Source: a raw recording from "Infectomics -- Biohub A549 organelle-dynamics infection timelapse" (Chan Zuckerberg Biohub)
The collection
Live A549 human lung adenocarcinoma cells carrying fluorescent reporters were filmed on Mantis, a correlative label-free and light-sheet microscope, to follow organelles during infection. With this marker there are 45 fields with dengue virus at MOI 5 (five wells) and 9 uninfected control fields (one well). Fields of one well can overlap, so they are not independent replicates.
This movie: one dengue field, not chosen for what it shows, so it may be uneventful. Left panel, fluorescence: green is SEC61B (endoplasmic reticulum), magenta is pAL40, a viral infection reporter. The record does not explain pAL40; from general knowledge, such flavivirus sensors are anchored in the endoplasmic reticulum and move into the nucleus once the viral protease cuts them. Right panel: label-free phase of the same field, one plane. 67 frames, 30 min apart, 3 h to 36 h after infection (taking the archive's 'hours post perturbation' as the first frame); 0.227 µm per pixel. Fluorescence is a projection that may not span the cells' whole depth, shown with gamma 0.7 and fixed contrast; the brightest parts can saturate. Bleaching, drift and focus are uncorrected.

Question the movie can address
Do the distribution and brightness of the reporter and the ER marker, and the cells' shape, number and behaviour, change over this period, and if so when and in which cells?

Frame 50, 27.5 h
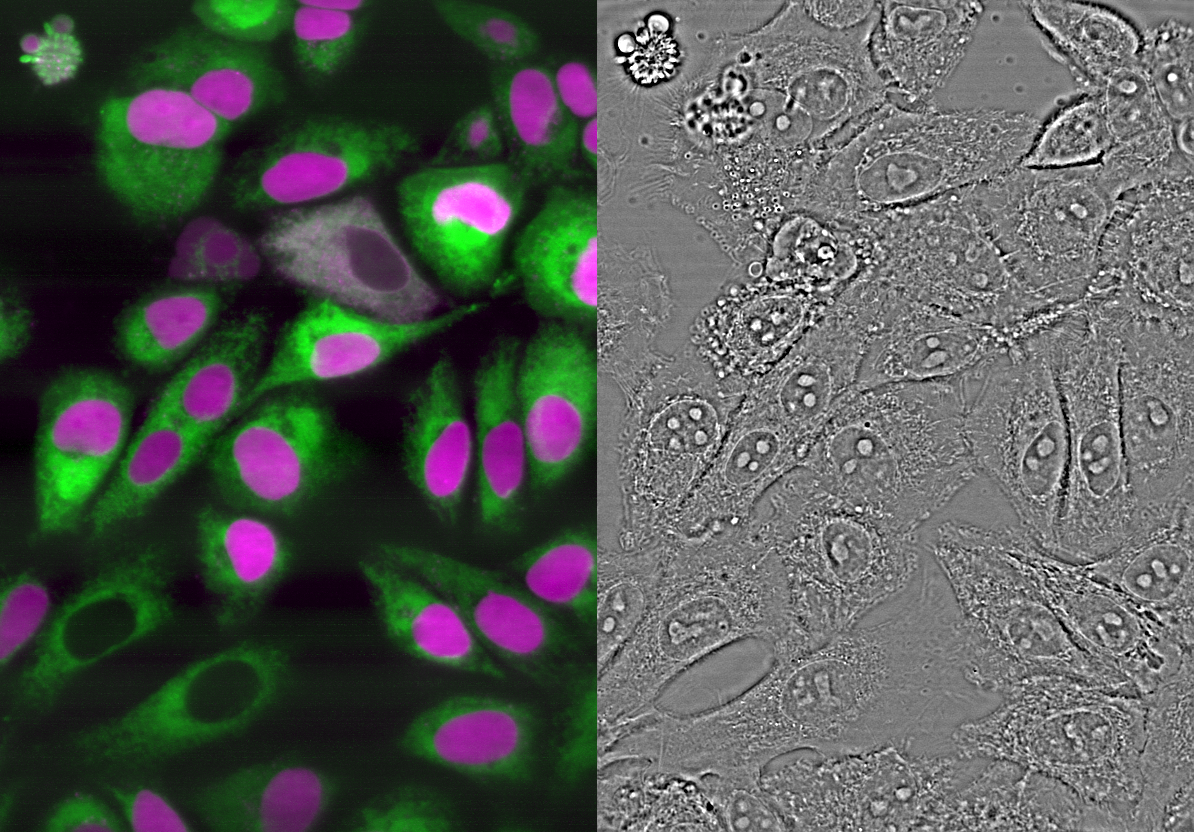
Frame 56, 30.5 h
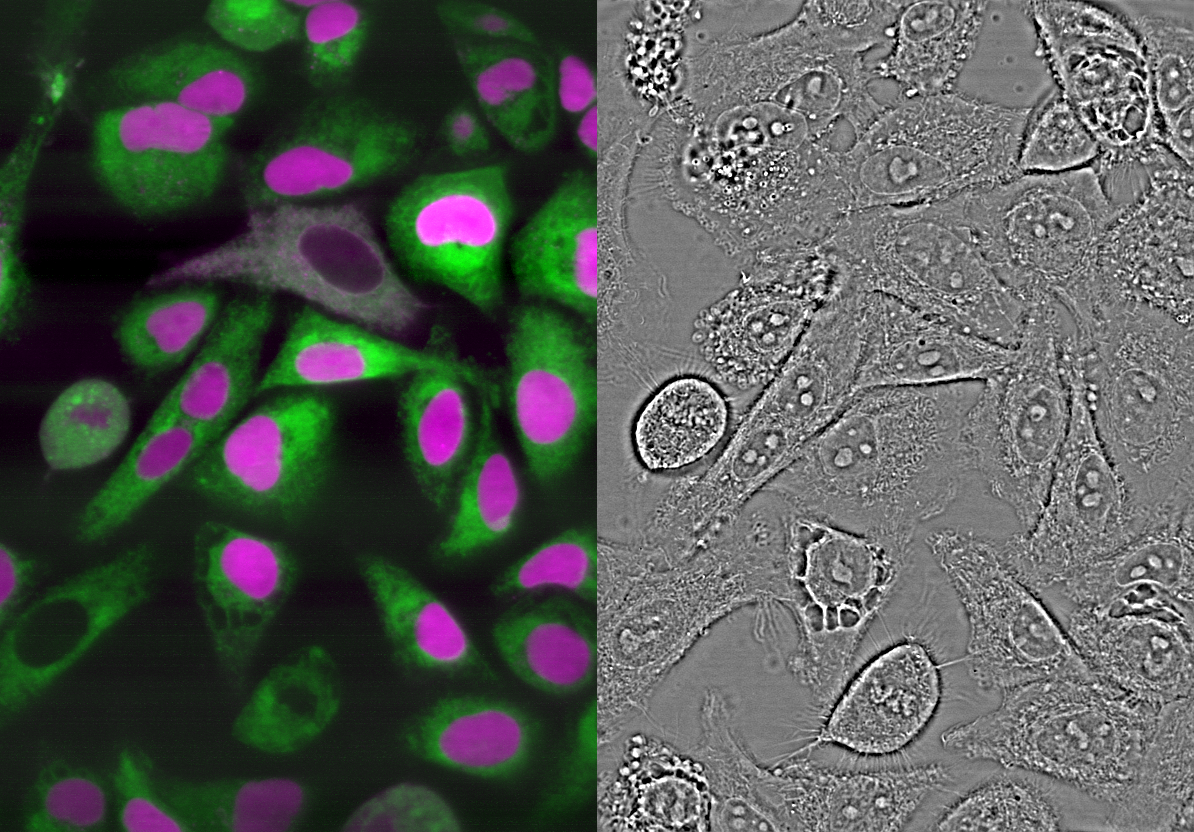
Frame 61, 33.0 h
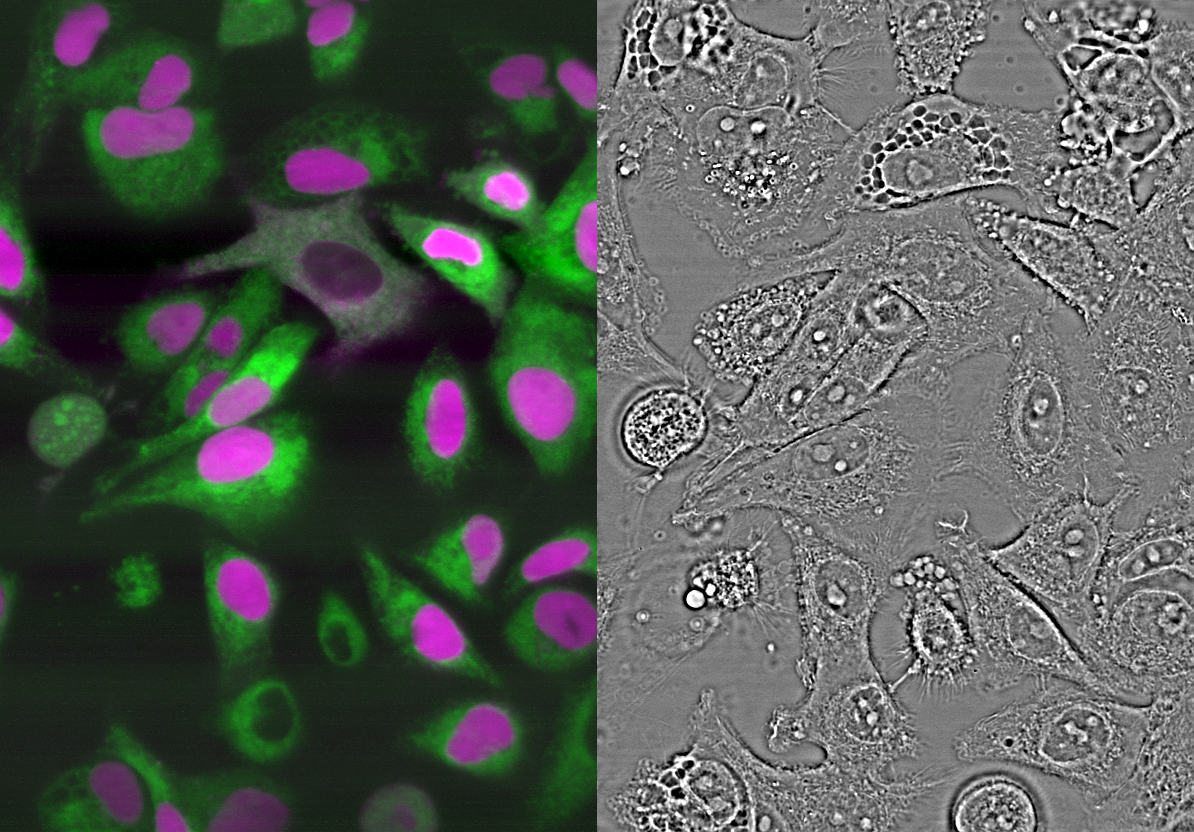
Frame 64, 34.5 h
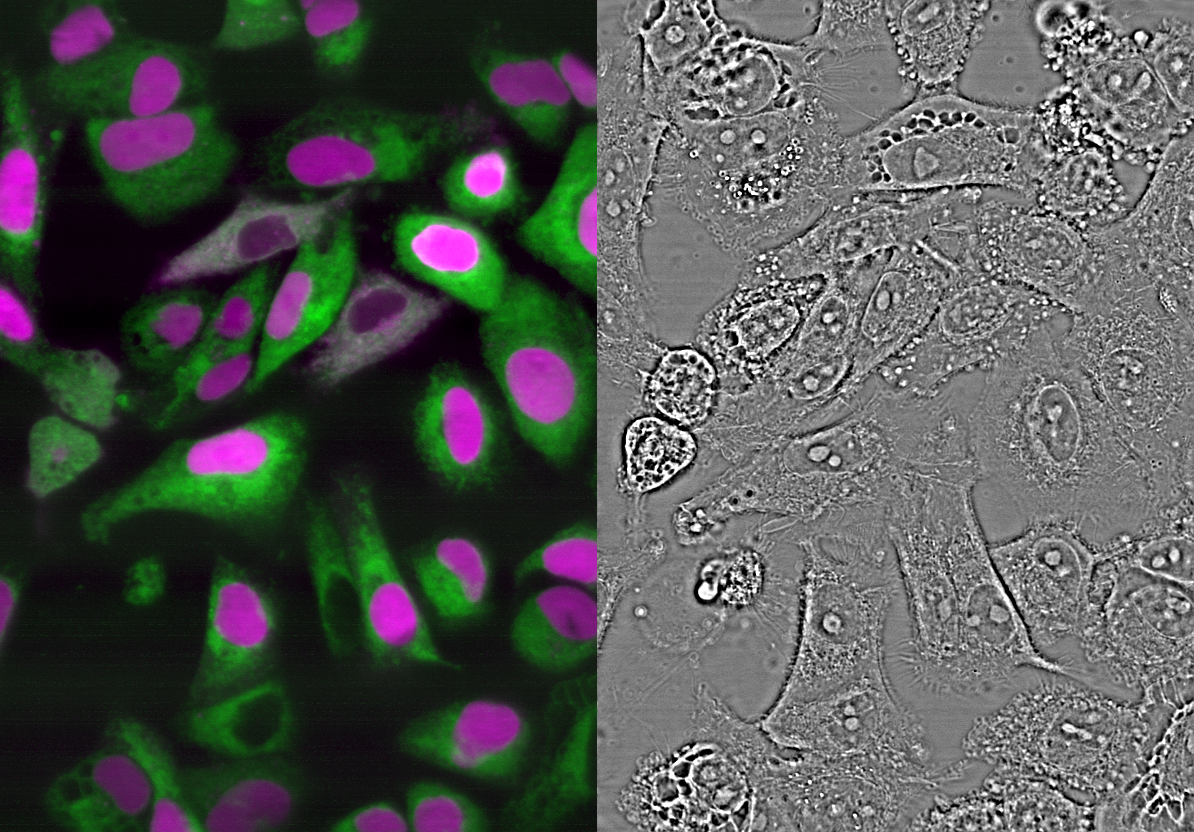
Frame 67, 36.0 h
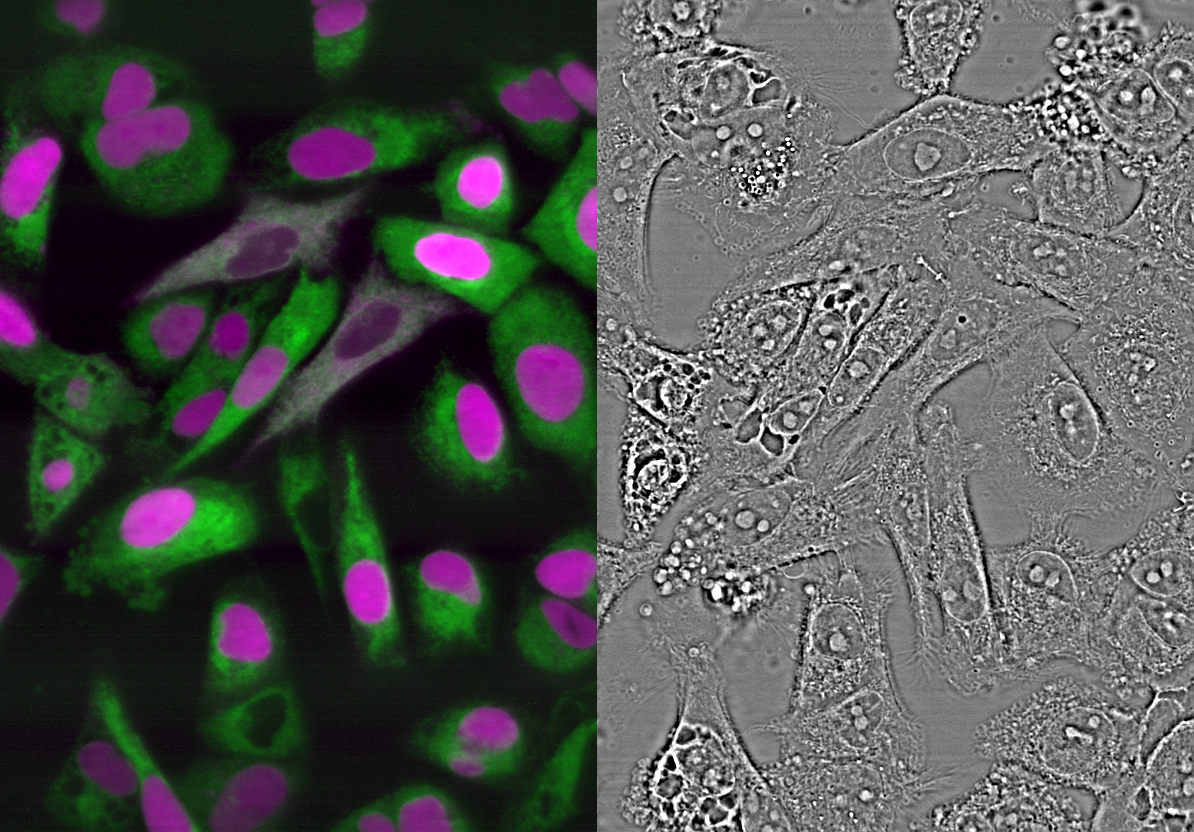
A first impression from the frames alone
Dense ER patch persists through mitosis and may pass unequally to daughters of unequal size. Seen: at 32 h pAL40 is dispersed, as after envelope breakdown, yet SEC61B stays concentrated on one side of an angular, incompletely rounded cell. By 33 h the lower daughter has a broad SEC61B-rich cytoplasm; the upper one is small with little ER. At 36 h the lower nucleus is still clearly larger, although both are strongly pAL40-positive. Known: mitotic ER usually redistributes fairly evenly. Inference: a remodelled, possibly replication-rich ER compartment may resist mitotic dispersal and be inherited unequally, giving sisters different viral loads. Height differences or ordinary asymmetric spreading could mimic this.

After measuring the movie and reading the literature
Infection-linked ER clump partly survives cell division
In 8 of 12 dengue-infected lung cells watched dividing, the endoplasmic reticulum stayed more clumped than in any of 10 uninfected cells measured at that stage, and in 3 of the 4 infected pairs that could be measured cleanly just after splitting one daughter got clearly more of it for its size.

Two tests this claim needs cannot be run here: staining for viral RNA or protein, and full-volume ER measurement. One that could be run went against the original cell. At the moment of cleavage its upper lobe held 33% of the ER and 34% of the freed reporter, which fills the cytoplasm and serves as a volume gauge. Its small sister received less ER mainly because it was a smaller cell, and the difference in ER concentration faded over the next hours.

What stands is the persistence. The mother carried a dense SEC61B patch beside its nucleus well before division. When the nuclear envelope broke down at 32 h the patch stayed on one side, where SEC61B was 2.34x the cell median and the volume gauge 0.75x. So neither thickness nor the projection explains it. The patch then lay in the lower lobe.

This is not unique to that cell. In 8 of 12 infected divisions, from four wells, mitotic ER was more clumped than in any of 10 uninfected mitoses; stricter outlines leave 6 or 7 of 12. Four infected divisions were not above the controls. A late division in the same well without a reporter response was clumped too, while two early ones were not, so viral cause is not proven. In the four telophase pairs that could be outlined cleanly, three (E1, E4, E5) differed 1.7-1.9x in ER per cytoplasm and the focal pair about 1.25x. Larger ratios in an earlier measurement were withdrawn after the outlines were seen to be wrong. Control cells lack a volume gauge, so this ratio has no uninfected counterpart; their sisters' SEC61B shares were somewhat more even (0.55 vs 0.60).

The patch resembles the perinuclear ER clusters where flaviviruses concentrate replication (PMC10754076), but here its identity is inferred. Uninfected human cells normally share ER about equally, and loss of RTN4 breaks this (PMC13337110), so interference with mitotic ER spreading is a possible mechanism, untested. I found no report that follows such clusters through host mitosis.

Limits: divisions chosen by eye, one control well, 30 min steps, dim controls also looking more clumped. Clumping falls in mitosis and both daughters often soon have a patch, so the structure partly dissolves or re-forms. Nothing shows that sisters differ in virus: the reporter agreed in six of nine pairs. The deciding experiment is blind, full-volume ER measurement with dsRNA and NS-protein staining in telophase pairs, against several control wells.

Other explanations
1. Ordinary unequal cell size: explains the focal total-ER difference (33% ER, 34% volume proxy). Does not explain E1, E4, E5. For the focal pair 0.85, for the phenomenon 0.25.
2. Thickness or projection: unlikely during mitosis because pAL40 does not follow the patch in 11 of 12. Possible once pAL40 is back in the nucleus (frames 61-67). 0.15. Nuclear re-import of pAL40 also weakens it as a telophase volume proxy.
3. Mitotic stage: frame 59 precedes rounding, so dispersal may be unfinished. Controls C6 and C9 at a similar stage are 1.34 and 1.91, so stage can account for part. Non-uniformity is also visible in dividing or rounded M frame 60 and E1 frames 38-39. 0.3.
4. Well, time, dim cells or selection: one control well; controls become more clumped when dim (rho -0.66), infected do not (-0.15). Infected cells are above controls at equal dimness, but L3, dim, late and reporter-negative, is too. 0.3.
5. ER stress or marker-induced ER aggregation rather than replication membrane: cannot be distinguished here. 0.3.
6. Unequal chromosome segregation giving unequal nuclei: DNA not imaged. 0.2.

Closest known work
NEAREST, PMC10754076 (opened, passages read): flaviviruses gather host ER into perinuclear main replication compartments with NS proteins and dsRNA, in Zika and also dengue. Same kind of structure. Its 'division rarely recorded' refers to clusters, not cells; the search for mitosis and daughter words found nothing on cell division. Left as new: following such clumps through host mitosis, and their sometimes unequal split.
PMC13337110 (opened): wild-type HeLa daughters receive similar ER; RTN4 knockout makes it asymmetric. Same outcome, no virus in the passages.
PMC7708840 (opened): crescent of dense Sec61beta ER overlapping Zika dsRNA; fixed cells.
PMC9640912 (opened): live dual reporter of ER and dengue infection by nuclear translocation; no mitosis passages found.
PMC4554919, PMC3874736 (not opened, abstract openings only): asymmetric ER partition in Drosophila neuroblasts; aberrant mitosis in bluetongue infection.

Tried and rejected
- WITHDRAWN: the ER-per-pAL40 ratios of 2.7x (E1), 2.2x (E4) and 2x (E9) from a check. On viewing the outlines, E1 and E9 included a neighbour's bright nucleus and E4 lost cytoplasm. Remeasured in a check: 1.7x, 1.75x, and about 1.5x (rough).
- E3, E10, E11 telophase ratios change with the threshold; not used.
- A check outlines of E2, E5 frame 28 and E9 failed; the hand outline of E1 is too large, so its 0.82 share is not relied on.
- Does the sister with more concentrated ER have brighter nuclear pAL40? 6 of 9 usable pairs yes: no support. The focal nuclei saturate (63% and 86% of pixels).
- Unequal daughter size as an infection effect: not supported (p=0.48).
- Controls have no dispersed pAL40, so ER per cytoplasm could not be measured in them; their mean SEC61B per area differed up to 1.37x, exceeded by 5 of 12 infected pairs.
- Not possible here: full-volume ER, dsRNA or NS staining, DNA, blind unselected sampling, a second control well.

